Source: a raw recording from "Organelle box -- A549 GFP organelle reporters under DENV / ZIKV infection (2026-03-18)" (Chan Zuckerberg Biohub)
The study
Live A549 human lung adenocarcinoma cells, each well carrying one of six GFP-tagged organelle markers, were imaged in 3D every 6 hours on a spinning-disk confocal. There were two uninfected wells, one Dengue-virus well and one Zika-virus well per marker. The collection allows organelles to be compared across these conditions.

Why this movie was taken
It is one field of an uninfected control well, one of 18 control fields with this marker (wells A6 and B6); no virus was added. Left: GFP-tagged RAB11A, a marker for recycling endosomes, as a maximum projection that may not span the whole cell depth, reduced in size, gamma 0.7, brightest parts possibly saturated. Right: the same field in label-free phase, one plane, reconstructed from brightfield. Scale 0.353 µm per pixel. There are only 4 frames, at 0, 6, 12 and 18 h after the first, so cells can move, divide or detach unseen between them. Contrast is fixed; bleaching, drift and focus are uncorrected. Fields of one well may overlap and are not independent replicates. Nobody chose this recording for what it shows.

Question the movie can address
Without virus, how do the RAB11A signal and the cells' number, shape and position compare across the four time points?

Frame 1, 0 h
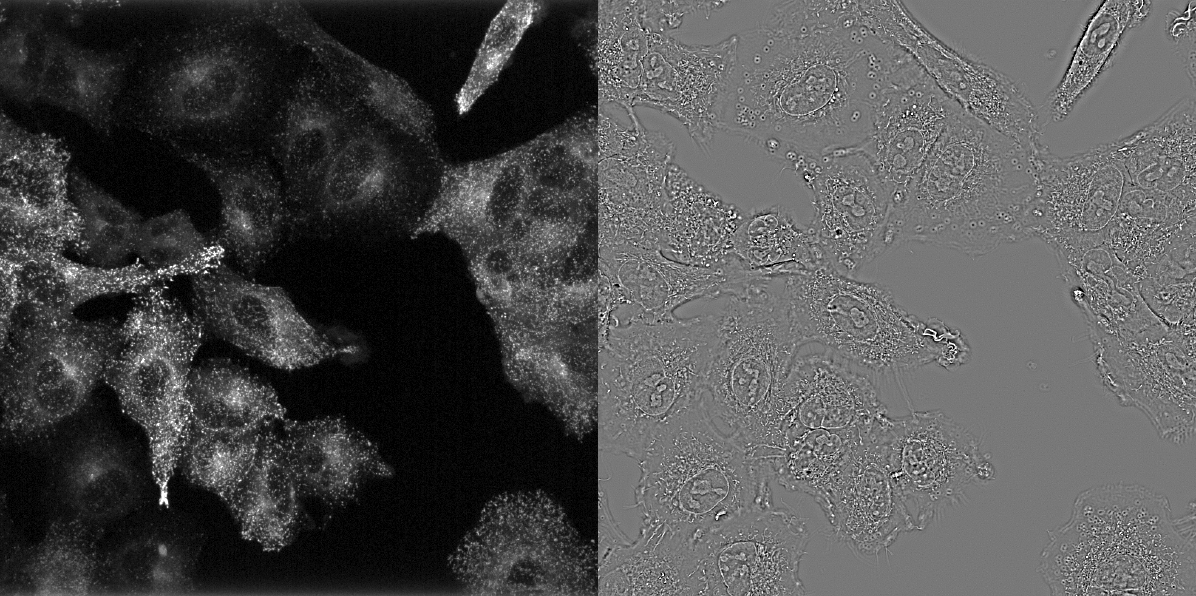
These A549 lung carcinoma cells continually take up pieces of their plasma membrane and send much of it back. RAB11A is a small GTPase that marks the slow arm of that return route: known work places it on a recycling compartment clustered near the centrosome and on carriers that motors move along microtubules to the surface, returning receptors and integrins. Flaviviruses remodel host membranes, so this virus-free field shows how much RAB11A, cell shape and cell number vary on their own over 18 h.

At the start the recycling system looks intact. RAB11A sits on many separate puncta spread through the cytoplasm, nuclei are largely excluded, and several cells in the close-up concentrate signal beside the nucleus, probably the pericentrosomal compartment. Puncta also crowd at the tips of narrow extensions, which could reflect delivery to, or retention in, protruding or retracting ends; thicker regions also add up in a projection. Neighbours differ greatly in brightness, probably from unequal tagged-protein levels, though cell thickness and projection depth contribute.

The cells form a subconfluent, patchy sheet around open substrate, most flat with clear nuclei and nucleoli in phase, plus an isolated spindle-shaped cell and a broadly spread one. I see no unambiguous mitotic figure. Direction of movement cannot be read from one frame.

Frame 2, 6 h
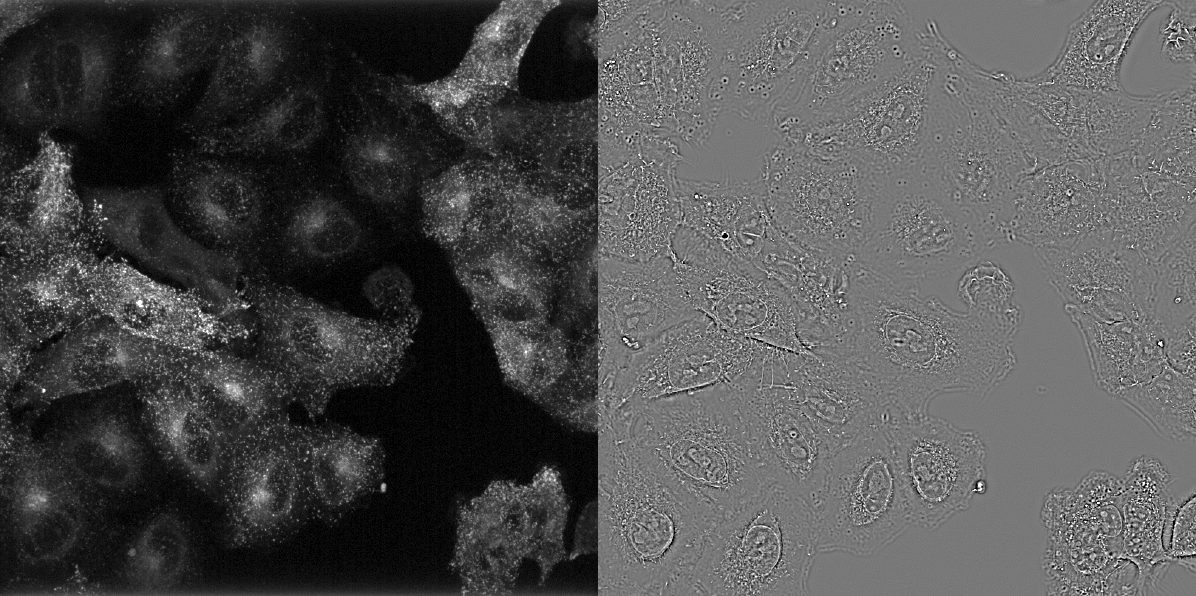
Over six hours the cells advance into open substrate while keeping RAB11A on separate puncta and juxtanuclear clusters, so this much reshaping needs no virus. The tapered cell facing the central gap has opened into a broad lamella, and the gap there has narrowed from roughly 45 to 20 µm; bare substrate falls from about a quarter to a seventh of the field. Cells also cover part of the upper gap, and a bright elongated cell at the upper edge, probably the formerly isolated spindle, touches its neighbours. Nuclei rise only slightly, from about 30 to 33, so spreading and migration are the likely causes.

The long narrow arms of 0 h are gone, but dense RAB11A at cell ends is not. A lobe on the bright cell at the lower edge holds about three times the signal of its body, and a blunt end at the left is also enriched, whereas the ragged end of the broad bright cell is not. Individual tips therefore change within six hours; retraction and extension cannot be distinguished, and local thickness may contribute. Several flat cells show compact clusters beside their nuclei, supporting a pericentrosomal compartment, while one dim elongated cell remains mostly diffuse, perhaps with more cytosolic RAB11A.

A dim rounded body sits on the advancing lamella; similar material was already at this cell's tip at 0 h, so it may be an attached fragment. Where one spread cell sat at the lower edge, phase now suggests at least two; division or arrival could explain this.

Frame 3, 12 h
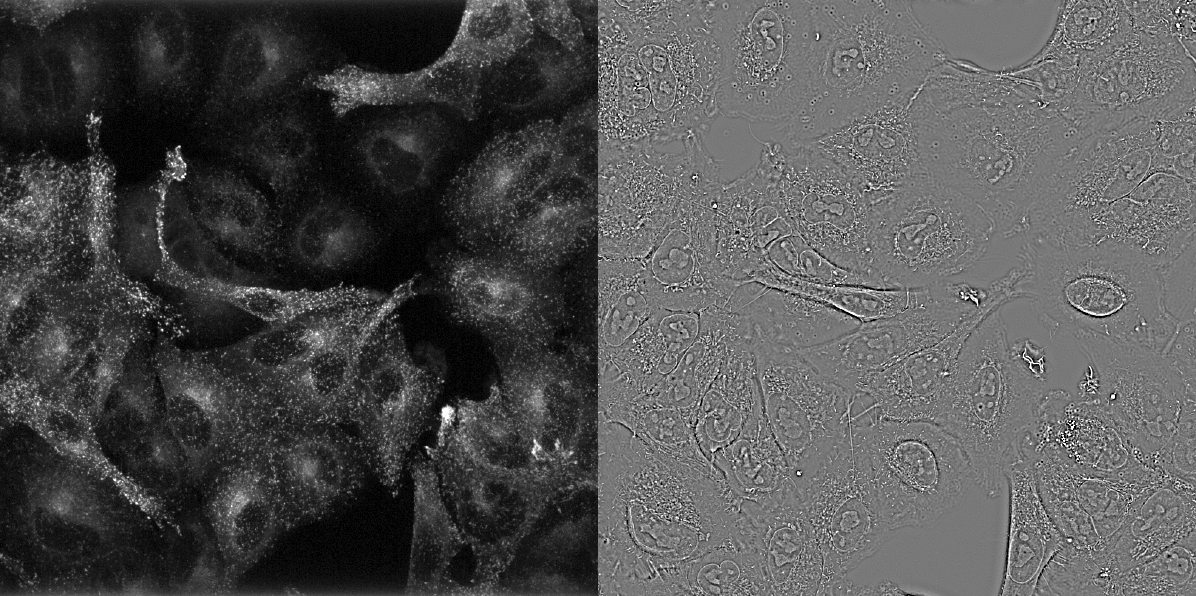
The gap between the central cells and the right-hand sheet has mostly filled, leaving narrow clear patches there plus larger open areas at the upper and lower edges; bare substrate is down to about a twentieth of the field. The central group shows several nuclei where one broad cell faced open space, and nuclei across the field rise from about 33 to 45. Spreading alone cannot add nuclei, so cells entered, divided or both; I see no mitotic figure.

Several cells are now strongly elongated, and RAB11A does not treat their ends alike. A thin, bent process ends in a knob about 2.5 times brighter than its cell body, and the blunt arm of the bright upper cell, reaching over its neighbours, is moderately enriched. A slender arm bridging toward the gap and the end of a long strand at the lower left are no brighter than their cell bodies. Narrowness alone is therefore not enough; delivery to an advancing end, compression of endosomes in a retracting tail, or local thickness could mark only some tips. Flatter cells keep their juxtanuclear clusters.

Compact refractile bodies appear in and around the narrowing gap. One, with dim RAB11A, is probably the body carried on the central cell's edge at 6 h and present at its tip at 0 h, so it need not record a new death. The nearby saturated clump could be debris or a retracting process, so it is not evidence of increased recycling.

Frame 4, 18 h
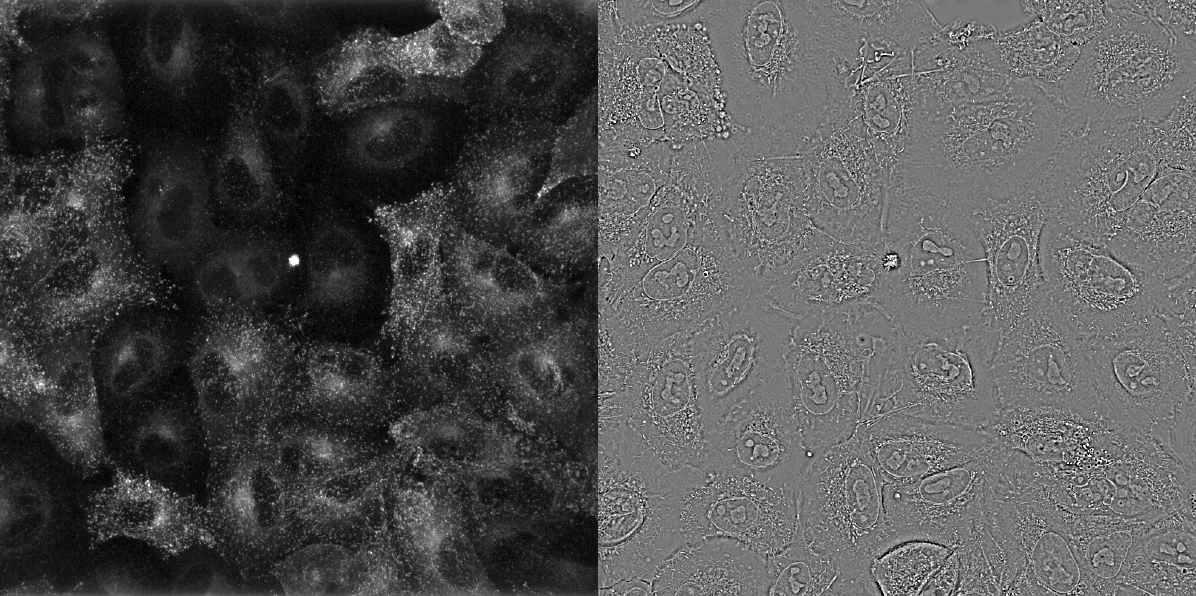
The cells have settled into an almost closed sheet, and RAB11A distribution follows their flatter shape. Phase shows cells over the former lower gap, clear substrate remains only at the upper edge, and the fluorescence-dark areas are largely occupied by dim expressers. Nuclei number about 44, much as at 12 h, so spreading and migration probably finished the closure without a large net gain of cells in view.

The long arms and bright-ended process of 12 h are gone, and puncta now spread through broad cytoplasm, with juxtanuclear clusters clear in many cells. Dense ends have not vanished: a pointed corner beside the central dim cells is packed with puncta, and a bright wedge pushes between two nuclei in the right-hand sheet. Peripheral enrichment thus survives without a long arm, while the recycling compartment probably stays near the centrosome.

At the upper left, two large nuclei lay side by side at 12 h, each with its own RAB11A cluster on its outer flank. Now one long nucleus remains, and where its partner lay there are two smaller signal-poor areas with separate clusters, the lower matching a small nucleus in phase. That cell has probably divided unseen, which could also explain its beaded, bleb-like margin, though retraction or stress remain possible. A domed cell at the lower edge may be rounding or respreading. The saturated central body matches refractile material, probably debris. Across 18 h without virus, shape and position vary far more than basic RAB11A organisation.

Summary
A549 cells take up plasma membrane and return part of it through RAB11A recycling endosomes, which, from other work, can gather near the centrosome or disperse as motors move them along microtubules or actin (PMC9124743). At 0 h RAB11A sat on scattered puncta and juxtanuclear clusters in a patchy sheet with wide gaps, and puncta crowded the tips of a few narrow extensions. By 6 h cells had spread into the upper and central gaps, the latter narrowing from roughly 45 to 20 µm, and those arms were gone, though other cell ends stayed dense. By 12 h only small patches of the central gap were left while open substrate remained at the upper and lower edges; several cells were elongated, and puncta packed some of their ends but not others. By 18 h the sheet was almost closed, cells were mostly flat and polygonal, and puncta lay across broad cytoplasm with clusters still beside many nuclei. Migration and spreading filled the space, with cell entry or division adding nuclei; no mitotic figure was caught, but one upper-left cell probably divided between 12 and 18 h. The recycling compartment kept its basic layout while the carriers' distribution partly followed cell shape.

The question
The movie answers this partly. RAB11A organisation is clear: puncta and juxtanuclear clusters appear in all four frames, and some dense cell ends do too, with the longest puncta-tipped arms at 0 and 12 h. Cell shape and position change strongly: bare substrate falls from about 23% of the field to 14%, 5% and under 1%. Counted by eye, nuclei number about 30, 33, 45 and 44, but most of the gain cannot be divided between mitosis and cells entering, and six-hour gaps prevent secure tracking. Total RAB11A cannot be compared reliably: the field's mean signal rises by about an eighth, less than the covered area does, expression differs greatly between cells, and bleaching and focus are uncorrected. Three other control fields also closed to 2% bare or less, and some contain rounded cells that look mitotic, so closure is not peculiar to this field; a few fields still cannot define normal variation or show what virus would change.

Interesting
1. RAB11A puncta crowd some cell ends in every frame, reaching two to three times the cell-body signal, yet two slender ends at 12 h show no enrichment. Carriers could be supplying an advancing tip or being squeezed into a retracting tail, and thickness may add. Placing the relative RAB25 at the cell edge is enough to drive protrusion (PMC12227070), but whether these RAB11A-rich ends advance is unknown. I am fairly sure of the enrichment and unsure of the cause. Imaging every minute with a membrane marker, plus thickness-corrected 3D density, would separate these.

2. Dim cells show mainly a juxtanuclear glow with faint puncta, whereas bright cells show many peripheral puncta (clearest at 18 h). Tagged RAB11A level might shift the balance toward carriers, or dim puncta may simply be lost near the noise. Confidence is low. Endogenous RAB11A staining and matched-exposure puncta counts against expression would test it.

3. Closely apposed nuclei occur at the upper left from 0 to 12 h and at the right at 12 and 18 h. Each nucleus has its own RAB11A cluster on its outer side, and a thin line of signal runs between the upper-left pair, which favours tightly joined neighbours over binucleate cells. RAB11 depletion raises multinucleation in HeLa cells (PMC12395799), so failed cytokinesis remains possible. I am confident of the pairing and moderately confident that the cells are separate. A membrane stain, and comparison with untagged A549, would tell.

